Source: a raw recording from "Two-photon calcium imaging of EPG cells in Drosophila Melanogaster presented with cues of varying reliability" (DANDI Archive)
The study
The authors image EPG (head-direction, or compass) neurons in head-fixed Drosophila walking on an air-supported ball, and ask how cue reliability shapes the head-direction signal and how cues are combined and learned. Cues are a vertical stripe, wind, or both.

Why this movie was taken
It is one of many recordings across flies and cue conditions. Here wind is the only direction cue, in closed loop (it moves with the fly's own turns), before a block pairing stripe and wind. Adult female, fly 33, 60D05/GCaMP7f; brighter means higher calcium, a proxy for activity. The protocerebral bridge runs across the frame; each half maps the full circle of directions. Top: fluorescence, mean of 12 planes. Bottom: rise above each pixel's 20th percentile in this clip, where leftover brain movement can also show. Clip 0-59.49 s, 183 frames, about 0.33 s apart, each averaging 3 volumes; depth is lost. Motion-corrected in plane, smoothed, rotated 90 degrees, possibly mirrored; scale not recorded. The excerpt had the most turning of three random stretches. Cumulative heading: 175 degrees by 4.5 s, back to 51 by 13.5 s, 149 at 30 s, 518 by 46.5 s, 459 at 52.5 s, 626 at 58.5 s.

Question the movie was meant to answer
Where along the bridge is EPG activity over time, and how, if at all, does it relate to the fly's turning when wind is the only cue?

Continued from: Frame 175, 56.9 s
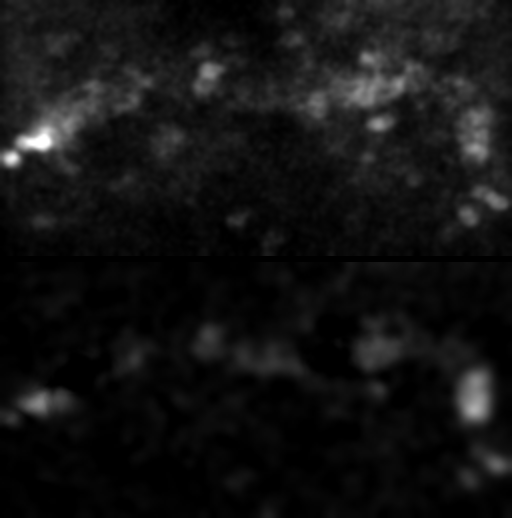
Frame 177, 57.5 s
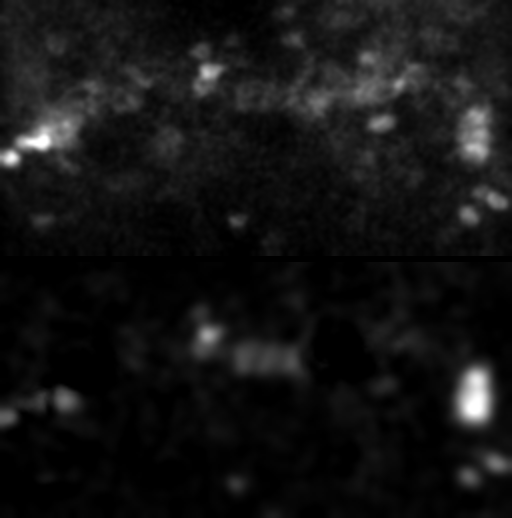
The EPG bump completes its jump and builds up across the wrap-around in both halves of the bridge. In the second half, the old core fades nearly to baseline by 57.5 s, while the far outer glomeruli strengthen steeply and the near-midline group also builds. The first half's inner-end patch brightens; its outer activity fades at the tip but persists just inward. Recurrent excitation probably builds the new bump as broad inhibition silences the old one, with slow GCaMP7f decay prolonging the core's fading.

The trail outward of the core fades rather than advancing, which weakens opposite rotation. Rotation through the midline side, or collapse and re-formation, could each give this result. PEN drive is likely, with wind's share unresolved. Heading is 615 degrees at 57 s, one lap beyond 255. The fly faced 254 at 37.5 s, when the bump held this same position, so the offset from heading is again close to its earlier value. The jump has therefore corrected the lag rather than created a new map.

The round body beside the second half's outer end now brightens with its patch, which supports shared EPG activity there.

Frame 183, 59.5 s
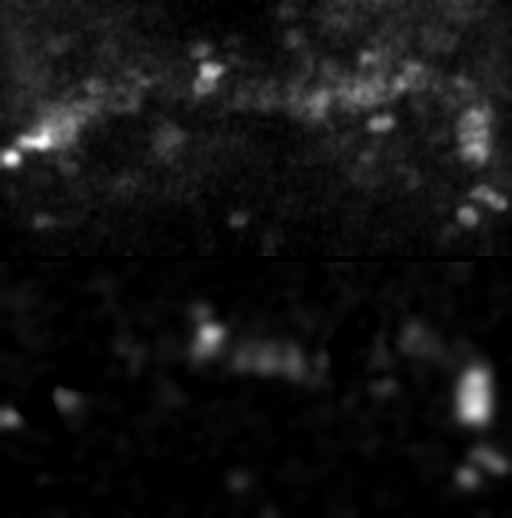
The EPG bump stops jumping and holds across the wrap-around in both halves of the bridge, but it weakens after its initial build-up. The second half's far outer glomeruli stay near their peak until 58.2 s, dim by 58.8 s, most on their inward side, then partly recover. The near-midline group and the first half's inner-end patch stay active, while the first half's outer tip falls quiet. The turn is nearly over, from 615 degrees at 57 s to 626 at 58.5 s, so recurrent excitation probably sustains this position as PEN drive eases.

From 58.8 s a faint fringe inward of the far outer patch returns and the old core brightens slightly in raw fluorescence. The bump is therefore broader than in its earlier holds, but one second of this is too little to call onward rotation.

Across the clip, both copies usually shift together, in the direction set by the fly's turning. They follow several turns closely, under-follow others, and catch up by jumping, returning repeatedly to about the same offset from heading. Wind may help to hold that offset, but this recording cannot separate it from self-motion input.

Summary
EPG neurons hold heading as one activity bump on a ring, copied in both halves of the bridge. From other work, recurrent excitation and broad inhibition sustain it, PEN neurons rotate it as the fly turns, and ring neurons anchor it to cues. Here GCaMP7f activity shifted from about 1.6 s, outward in the first half and toward the midline in the second, then returned from about 5 s. It held from 8.8 to 13.7 s, made excursions out and back around 15-20 s and 24-30 s, and jumped across the wrap-around between 34.0 and 35.3 s. It stayed there until about 41 s, was divided until about 45 s, then settled on the glomeruli expected after a full lap and moved to the long-held position by 47.4 s as the fly turned back. It made another brief excursion around 53.9 s, slipped back, and jumped to the wrap-around again at 56.5-57.5 s. Holds alternated with graded shifts and fast transfers.

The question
Largely answered for position and turning, not for wind. The 20.9 s frame places activity in the first half's middle and the second half's inner-to-middle glomeruli; 35.3 and 59.5 s place it in the second half's far outer and near-midline glomeruli. Rising heading moves the second half's bump toward the midline, falling heading moves it back. Over the clip the bump's offset from heading is more constant than for any time-shifted pairing (0.73 against at most 0.50, where 1 is perfect). From 15 to 29 s it followed each reversal with about 0.7 of the fly's turning, and its offset at 46-53 s, after a lap, was near the same value. It under-followed the first turn (about 30 of 149 degrees), a 68-degree turn at 9-13.5 s, and one of about 100 degrees at 52.5-56 s. Wind's role stays open: there is no wind-off comparison, and the compass also follows turning in darkness, with some drift (PMC5440168).

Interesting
1. The bump under-follows some turns and then catches up in a jump (30-36 s, 53-58 s), returning to a similar offset. This could mean correction by wind, or preferred places in the network that let go only under strong drive. The pattern is fairly clear, the cause is not. In a minute from the same fly with stripe and wind, rising heading moved the bump the same way, but tracking was no closer. Compare catch-up with wind on, off and suddenly displaced.

2. After the fastest turn, 126 degrees in 1.5 s, activity was divided for about 4 s before it matched the completed lap. Two groups may have competed, or the crossing was too fast and too weakly reported by some glomeruli. Moderate confidence. Image the ellipsoid body faster during such turns.

3. The first half's inner-end patch and several round bodies follow the bump with about 2 s of extra slowness, so they are probably EPG cell bodies, not bump. The outermost glomeruli of that half probably reach the edge of the imaged area, which would help explain missing partners, but not the bright outer spot at 20-22 s. Fairly sure of the slowness, less of the identity. Use unprojected volumes and single-cell labelling.

